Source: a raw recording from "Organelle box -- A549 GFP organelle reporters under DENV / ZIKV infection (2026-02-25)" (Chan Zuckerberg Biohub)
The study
Live A549 human lung adenocarcinoma cells, each well carrying one GFP-tagged organelle marker, are filmed in 3D every 6 h under dengue virus, Zika virus or uninfected conditions (two control wells). The collection allows organelle reporters and label-free appearance to be compared across conditions.

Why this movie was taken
It is one of 9 dengue fields with this marker, all from well C3; fields may overlap and are not independent replicates. It was not chosen for what it shows and may be uneventful. Left: GFP-tagged NCLN, marking endoplasmic reticulum, as a maximum projection that may not span the whole cell depth (gamma 0.7, fixed contrast, reduced in size; the brightest parts can saturate). Right: label-free phase reconstructed from brightfield, one plane. Spinning-disk confocal, 0.352 µm per pixel. Four frames, at 0, 6, 12 and 18 h after the first; filming began a few hours after virus was added, dose not given. No channel reports which cells are infected. Cells can move, divide or detach unseen between frames. No correction for bleaching, drift or focus was added.

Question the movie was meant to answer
Do the distribution and brightness of the NCLN reporter, and cell shape, number and texture in phase, change over 18 h in a dengue-exposed well, and if so how?

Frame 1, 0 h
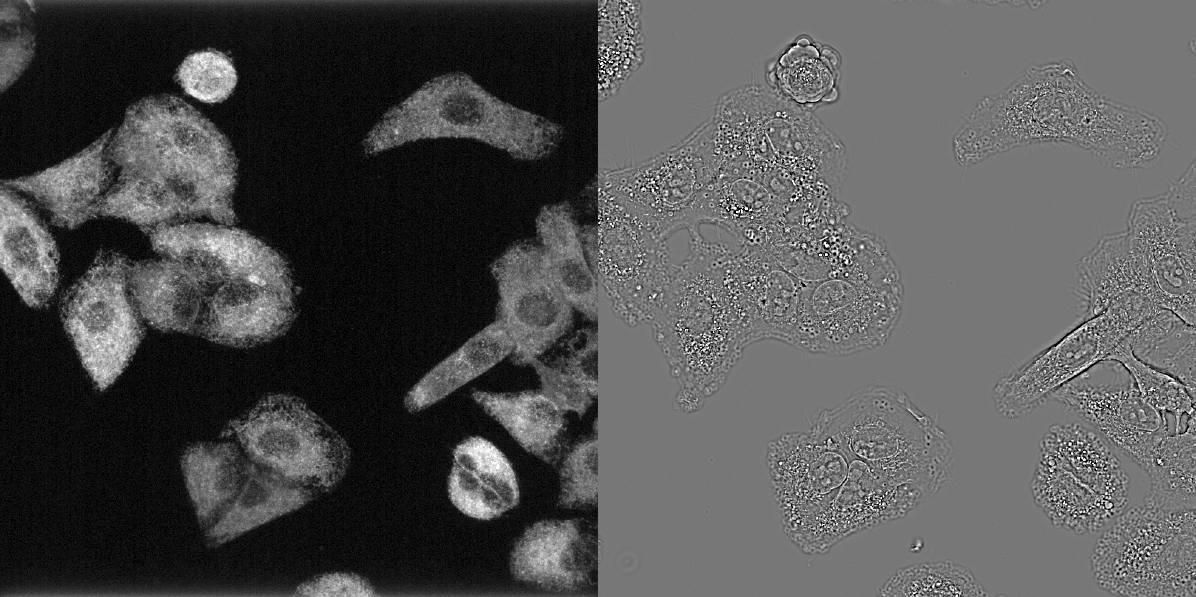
NCLN (nicalin) is an ER membrane protein that works beside the Sec61 channel, in a complex that helps ribosomes insert multi-spanning proteins (PMC9630114), so the GFP reporter traces the ER where A549 cells build membrane proteins. From other work, dengue depends on ER insertion machinery such as the EMC (PMC6521869); whether it needs NCLN itself is not something this record can show. The viral polyprotein is threaded through the ER membrane, which the virus then gathers into replication compartments, often near the nucleus (PMC10754076). The movie can test whether ER layout, NCLN level or cell health shifts over 18 h, but not which cells are infected.

At this first time point, a few hours into exposure, most cells look healthy: they lie spread in small epithelial islands, with granular cytoplasm and clear nuclei in phase. Their ER fills the cytoplasm, dense around dim nuclei and opening into a lacy network at thin margins. Brightness differs between cells, probably from both expression and thickness. One cell has a compact NCLN-rich patch beside its nucleus; this could be stacked or overlapping ER, and alone is no sign of infection. Two compact, bright cells meet along a straight boundary and may be sisters, but each half shows more than one dark nuclear profile, so lobed or paired nuclei make a recent division uncertain. One rounded cell is ringed by blebs largely lacking NCLN; it may be apoptotic or a blebbing mitotic cell, and its cause is unknown.

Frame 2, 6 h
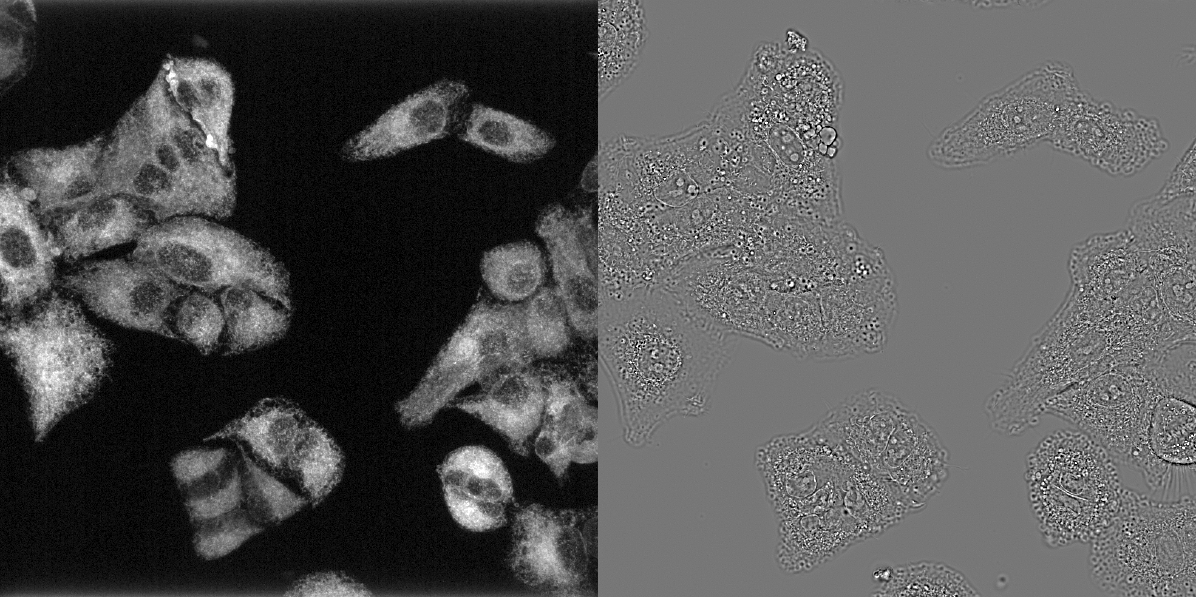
Growth and rearrangement dominate this interval, not virus-like damage. The lone elongated cell has become two cells of similar brightness that meet end to end, most likely through division. The lower island has probably divided too: its lacy cell now holds two nuclei with a boundary between them, and the two dim cells beside it have become about four smaller NCLN-filled blocks. At the right edge, one cell has rounded up and is held by fine retraction fibres, probably in mitosis. In the left island, cells have nearly closed their gap, and two small compact cells now lie beneath a large one, perhaps new daughters.

The rounded blebbing cell is gone. A spread, NCLN-bright cell with two dim nuclear profiles now occupies its place, edged by NCLN-bright fragments and phase-dense blebs, and no neighbour is an obvious source for it. The blebbing cell therefore probably settled and respread, perhaps after mitosis, shedding fragments; death followed by a neighbour moving in remains possible. The earlier NCLN-rich patch beside a nucleus has not persisted, favouring transient overlap. The compact pair has not spread, which weakens the idea of a recent division.

NCLN still fills the cytoplasm around dim nuclei, with no shared perinuclear clustering or brightness shift: its signal grew only about as much as the area covered by cells. Any early viral remodelling is absent here or too subtle for this reporter.

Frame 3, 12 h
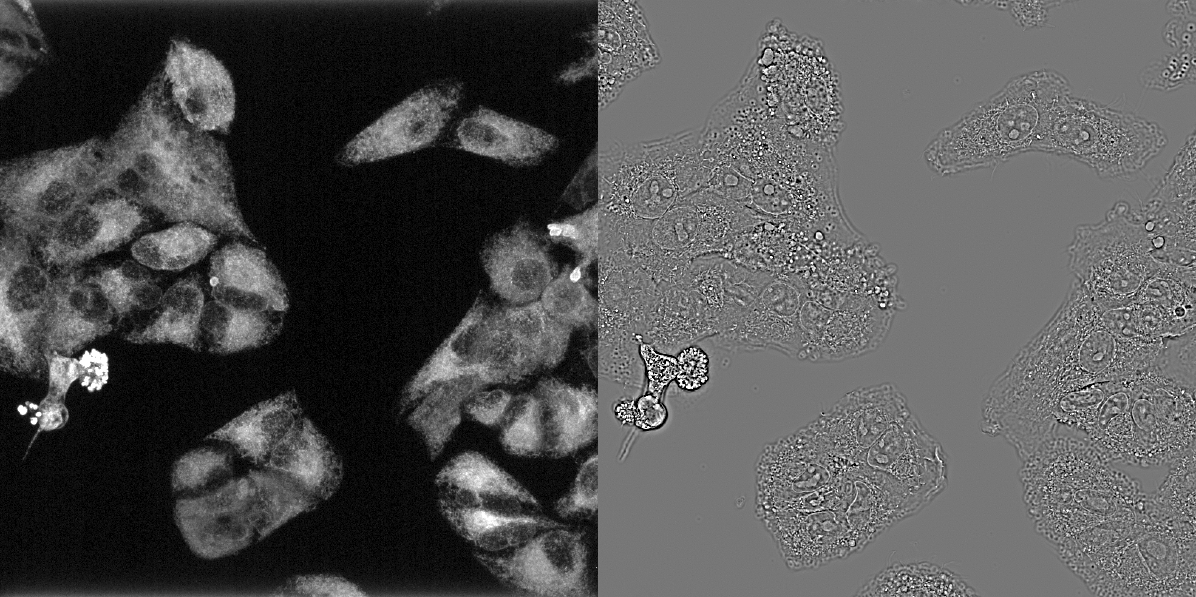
One cell has now collapsed and is almost certainly dying, while the rest of the population keeps growing. The spread, tapering cell below the left island has been replaced by a shrunken, phase-dense body with clustered blebs, still tethered by a thin retraction fibre. Its ER has probably condensed and broken into NCLN-bright beads, so the brightness most likely reflects compaction rather than new synthesis. Apoptosis fits best, but dengue cannot be separated from ordinary death. Similar fragments on the right island may be debris from another cell.

The left island has knitted together, with more compact cells, probably through further division. Near where a cell had rounded up at the right edge, compact cells now face each other across a shared boundary, consistent with a completed division. Beside the right island, the compact pair has finally spread and joined its neighbours. Because it stayed compact for at least 6 h, its spreading reads better as a late change in attachment than as daughters settling after a division.

In several crowded cells, NCLN is densest on one side of the nucleus. That could be early ER remodelling, but crowding or recent division explains it equally well. Across the left island the ER still reaches most of the cell area, and the isolated pair keeps its earlier layout and brightness.

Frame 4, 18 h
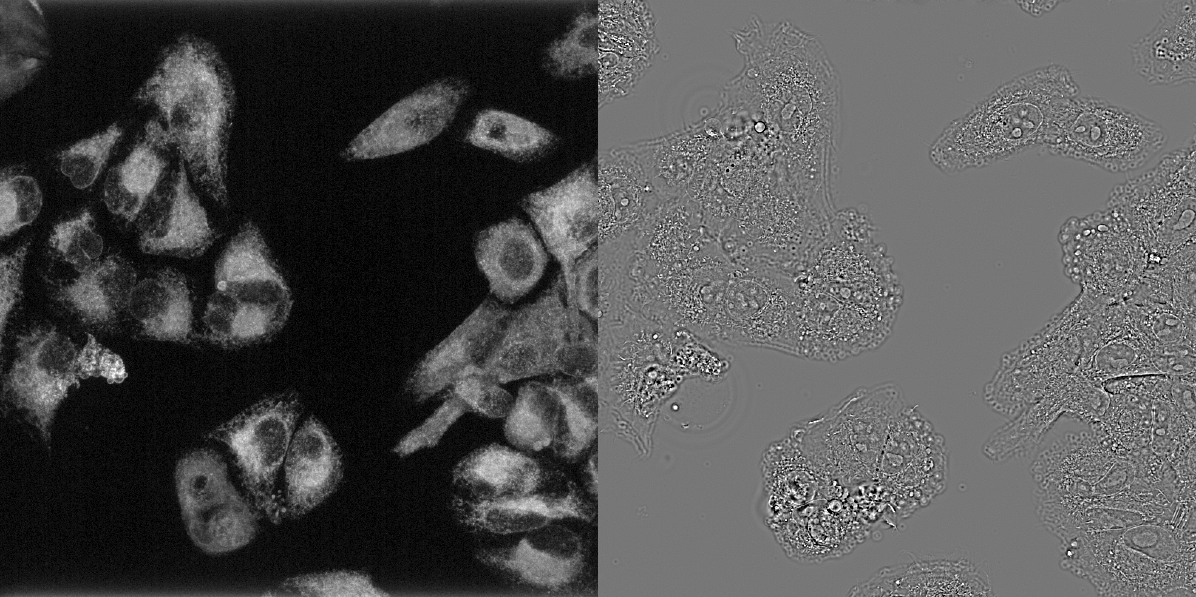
The ER in many left-island cells has drawn into a dense mass on one side of the nucleus, strengthening the 12 h hint of remodelling. NCLN is sparse at their margins and a thin nuclear-envelope rim stands out; some nuclei look indented by the mass. NCLN now covers about 53% of the island's phase area, down from 73% at 12 h, and its mean signal there has fallen by about a third. Phase still shows a joined sheet, so the dark gaps are probably ER-poor margins rather than lost contacts.

In other work, dengue and Zika gather ER membranes near the nucleus (PMC10754076), so infection could explain this. Crowding alone fits less well, because denser uninfected fields keep their cytoplasm filled at the same time. A shifted projection depth may still hide thin margins, and the isolated pair shows a slightly wider NCLN gap; but the right island keeps its coverage and lacy margins remain visible in the lower island, so any such effect would have to be local. Some cells at the lower end of the right island also hold one-sided masses.

The dying cell's place now holds a spread cell beside a dimmer, beaded remnant, probably a neighbour crawling over the corpse. In the lower island, phase-dense vesicles cross the dim, smooth cells and an NCLN-poor gap where a cell had lain at 12 h; a few NCLN beads remain there, suggesting that it died or was displaced. The smooth NCLN itself is not new, since cells there looked that way from the start. Infection remains unproven.

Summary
NCLN sits in the ER membrane beside Sec61 and helps insert multi-spanning proteins, so this reporter follows the membrane that A549 cells use for such proteins and that, in other work, dengue reshapes for replication. At 0 h the ER filled most spread cells, dense around nuclei and lacy at margins, while one rounded cell blebbed. By 6 h the lone elongated cell had become two, the lower island had probably divided as well, another cell had rounded up, and a spread NCLN-bright cell edged by fragments occupied the blebbing cell's place. By 12 h the left island had gained compact cells, and a tapering cell below it had collapsed into a beaded, NCLN-bright body, probably by apoptosis. By 18 h many left-island cells held their ER in a dense mass beside the nucleus, although phase still showed a joined sheet. A spread cell now lay beside the dimmer remnant of the collapsed cell, and phase-dense vesicles and an NCLN-poor gap had appeared in the lower island.

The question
The movie answers this partly. NCLN distribution changes: it is broadly cytoplasmic at 0 and 6 h, unevenly placed in some crowded cells at 12 h, and clearly juxtanuclear in many left-island cells at 18 h, where NCLN coverage of the cell area falls from 73% to 53% and mean signal by about a third in the last 6 h. The right island keeps its coverage (65–70% throughout), though some of its lower cells hold one-sided masses. Brightness shows no common rise; most of the late fall lies in the left island, and the brightest signal belongs to compact or dying cells. Cell area rises by about a fifth and cell number appears to rise through probable divisions, despite one near-certain death (12 h) and a possible loss in the lower island (18 h). Phase texture changes mainly locally, with blebs and vesicles. In three uninfected fields from two wells, NCLN coverage held or rose from 6 to 18 h despite equal or greater crowding, whereas two other dengue fields showed small late falls and, by eye, more dying cells. This favours an effect linked to the dengue-exposed well, but all dengue fields come from that one well and no infection marker is present, so no cell's change can be assigned to virus; local projection depth remains an alternative.

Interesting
1. ER withdraws from cell margins in the left island while the sheet stays joined (18 h). This could be viral gathering of ER membrane, which in Zika-infected HeLa cells rises from about 16 h after infection and does not need microtubules (PMC10754076), or an infection-independent change in how microtubules hold the ER outward. I am fairly sure of the pattern but unsure of the cause, because thin margins may lie outside the projection. Full-depth stacks with NS3 or double-stranded RNA staining, a second ER marker and replicate wells would test it; microtubule disruption would help separate the two.

2. Phase-dense vesicles cross the lower island and an NCLN-poor gap, with a few NCLN beads, replaces a cell present at 12 h (18 h). That cell may have died and been partly taken up by its dim, smooth neighbours, or it may have been pushed out of the imaged depth. The smooth NCLN is probably not a stress sign, as it was there from 0 h and similar cells occur in uninfected fields. Confidence is moderate for the loss and low for its cause. Faster imaging with a luminal ER marker and a death dye would help.

3. A spread cell occupies the collapsed cell's place beside a shrunken remnant (12–18 h). A neighbour may be covering or engulfing the corpse. Confidence is moderate for replacement and low for engulfment. Imaging every few minutes with membrane and acidification markers would distinguish them.

